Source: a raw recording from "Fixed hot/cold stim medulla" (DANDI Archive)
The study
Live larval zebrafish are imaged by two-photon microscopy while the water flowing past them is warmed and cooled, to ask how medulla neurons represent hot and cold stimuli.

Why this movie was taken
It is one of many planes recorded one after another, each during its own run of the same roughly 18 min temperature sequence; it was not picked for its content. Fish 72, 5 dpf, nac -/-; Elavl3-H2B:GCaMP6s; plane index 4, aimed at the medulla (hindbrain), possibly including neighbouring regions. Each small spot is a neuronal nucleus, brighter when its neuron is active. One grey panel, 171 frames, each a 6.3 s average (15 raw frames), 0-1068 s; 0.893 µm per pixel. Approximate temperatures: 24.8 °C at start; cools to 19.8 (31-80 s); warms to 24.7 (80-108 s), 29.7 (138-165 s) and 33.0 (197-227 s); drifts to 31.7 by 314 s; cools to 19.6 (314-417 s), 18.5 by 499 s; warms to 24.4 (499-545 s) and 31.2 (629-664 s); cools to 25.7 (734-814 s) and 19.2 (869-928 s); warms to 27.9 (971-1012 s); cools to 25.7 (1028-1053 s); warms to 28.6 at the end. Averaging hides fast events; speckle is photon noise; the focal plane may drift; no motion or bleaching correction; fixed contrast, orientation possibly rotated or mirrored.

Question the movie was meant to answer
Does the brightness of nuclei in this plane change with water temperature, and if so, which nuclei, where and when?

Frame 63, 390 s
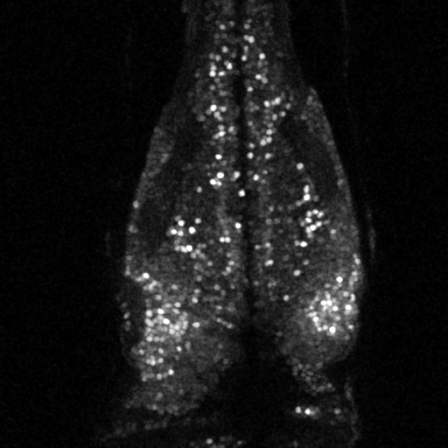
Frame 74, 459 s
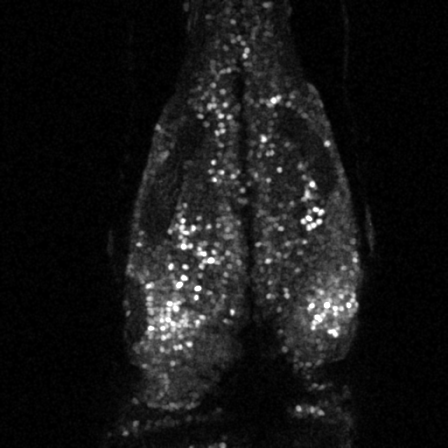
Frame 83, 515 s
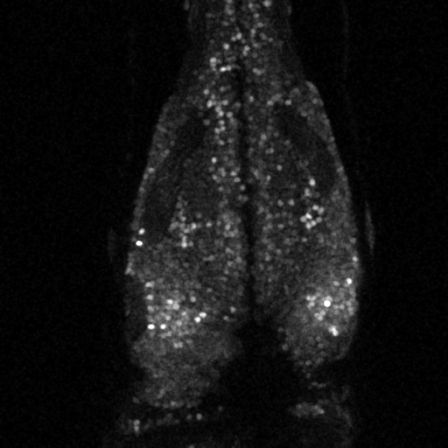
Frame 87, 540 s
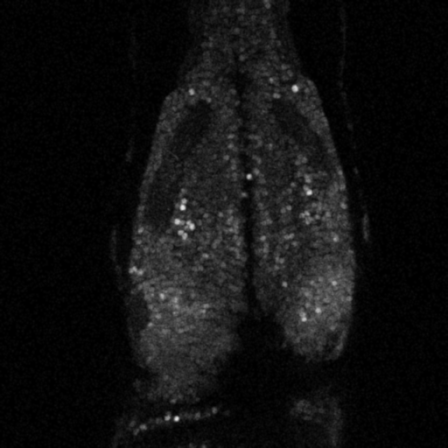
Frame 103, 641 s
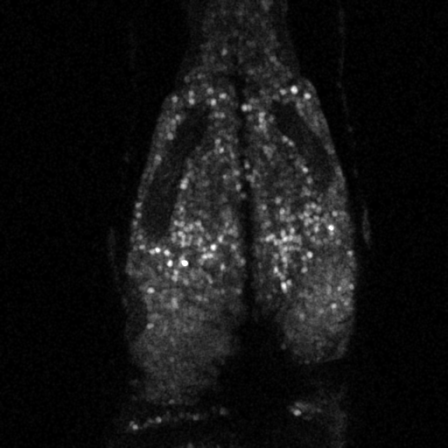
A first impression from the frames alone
Cold-active lobes switch off when warming starts, at temperatures where they are strongly active during cooling. The lobes become distinct near 24-25 °C in the three large coolings (starting near 25, 32 and 24.5 °C), which suggests a level component. Yet they lose much of their extra brightness near 20-21 °C soon after each rewarming begins: 88 s, 515 s against 484 s, and 986 s against 911 s at about the same 21 °C. They stay active through the cold hold at 427-484 s, so this is not simple adaptation. One explanation is sustained cold drive gated or inhibited by a rising-temperature signal. Such hysteresis would make the same water read differently depending on whether it is improving or worsening. Lag between the water probe and the skin, nuclear calcium clearance and plane movement would distort the loop, but clearance delays should prolong activity on warming, not shorten it.

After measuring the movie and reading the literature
Cold-active hindbrain cells adapt to recent temperature
Hindbrain neurons that light up in cold water are dimmer during rewarming than during cooling at the same temperature after two long cold spells but not after a brief one, which fits ordinary adaptation over tens of seconds better than a special 'off' signal triggered by warming.

Many neurons in this fish's hindbrain brighten as water cools, most visibly in two rostral lateral lobes. The first reader saw them dim early in rewarming, at temperatures where they had been bright on the way down. This is clear in one of three cold episodes, fragile in another and absent cell by cell in the first. In the second, half the lobes' extra light is gone by 20.6 C, and 88% of 176 lobe cells are brighter on cooling than on warming at 21.5 C. That loop survives a 6 s timing error in six of six movies; the third episode's loop does not survive in any. In the first, only 40% of cells show it.

The image moves with temperature, but quiet structure still matched the cold reference when the cells had dimmed, and neighbouring plane 5 dims too. Depth slips afterwards. Nor is it a property of the lobes, since mid and caudal cells share it.

A signal of rising temperature that shuts off cold drive is not needed. At 26.2 C, during cooling, cold cells chosen from the first 300 s are less active after the cold spell than after hot water in six of six movies, in 1224 of 1411 cells against the later hot period. Lobe light counted without regard to cell identity agrees. At 25 C the contrast holds in 1058 of 1411 cells, but not in the best depth-matched movie, where it is 83 of 160. Depth match between the 26.2 C windows is poor (0.58 to 0.84), so the size of these contrasts is uncertain.

We then fitted models without those windows. A reference sliding toward recent temperature over 19 to 50 s predicted them better than a symmetric rate term in six of six movies and better than a warming gate in five of six; the gate did better in fish 85 and nearly as well in fish 88. Adding a gate to adaptation changed the error by at most 0.003. The faster first rewarming, which should gate most strongly against the second, shows no clear loop, though slow calcium weakens that point.

What is seen is a history-dependent loop in cold cells. Adaptation is inferred, and whether it lies in skin receptors or brain is untested. A small real gate remains possible. Mouse cool-driven fibres fall silent on warming in a similar way, and insect cold receptors behave likewise. No paper on this dataset was found. This looks like familiar sensory adaptation in a new place, worth modest interest.

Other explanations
A. Cold drive gated by a rising-temperature signal: about 15% as a real added component. For: beats level alone in 6 of 6; best held-out error in fish 85. Against: once adaptation or rate is included it adds at most 0.005 R2; alone it predicts 0.22 and 0.20 at 1036-1052 s in planes 4 and 5, observed 0.03 and 0.04 (it is right in plane 10); the first rewarming is faster than the second yet has no clear loop, though lagging calcium after a brief dip weakens this. 
B. Probe or timing lag: about 5% as the full account, but enough for the 3rd event, whose loop closes near 6 s. For: level with a 12-18 s lead fits at R2 0.80-0.91. Against: no one lag closes all loops; most fall onsets follow the probe's turn by -2 to +13 s, exceptions -4 and -15 s. 
C. Depth change: under 5% for the early fall (structure matched), perhaps 15% as a substantial part of the later history contrasts, where match is poor. 
D. Direct temperature effect on GCaMP, or slow clearance. The first has no history dependence; the second widens the warming side, opposite to event 2. 
E. Symmetric level plus rate, no sliding reference: about 15%. Fits at R2 0.906-0.956 but is worse on held-out windows in 6 of 6 movies and overpredicts 1036-1052 s (0.18 v 0.03, plane 4). It is close kin to adaptation and shares the conclusion that no special warming gate is needed.

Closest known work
Nearest opened: PMC7272120, mouse cool-driven C-fibres that fire at rest, rise on cooling and fall on warming. Same: warming cuts cool-driven activity. Differs: mammal primary afferents; the passages read do not test matched-temperature loops or cold history. Left as new: the history-dependent loop across larval zebrafish hindbrain cold cells. 
PMC4843090 (opened): review, insect cold receptors excited by cooling and inhibited by warming; different animal and stage. 
PMC5392520 (opened): mouse TRPM8 afferents; only reference lists came back, not usable. 
PMC10624821 (abstract only): Drosophila second-order thermosensory ON transients; different question. 
Memory leads, not tested: Hensel's phasic-tonic cold receptors; adapting cold cells in mouse spinal cord (Ran 2016); zebrafish heat coding (Haesemeyer 2018; the ids tried were not in the collection).

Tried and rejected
Level, lagged level, symmetric rate, warming gate, adaptation and combinations, then held-out windows with a freed time constant. My earlier claim that the reference lasts minutes is withdrawn: a check forced at least 60 s; freed, it is 19-50 s. Lag sweep 0-24 s. Structure control, with the later large shifts as its positive case. Image shift as an internal thermometer: onsets too scattered. Heat cells as a mirror: mixed. First registration script failed on a library argument. 
Projection, averaging, excerpting: single planes, no projection, whole recording, no excerpt. The 6.3 s averaging matters: 3 s of timing decides the weak first-event loop and about 6 s the third, but not the second. Fixed-gamma display was inverted before measuring. Temperatures were interpolated from listed breakpoints.

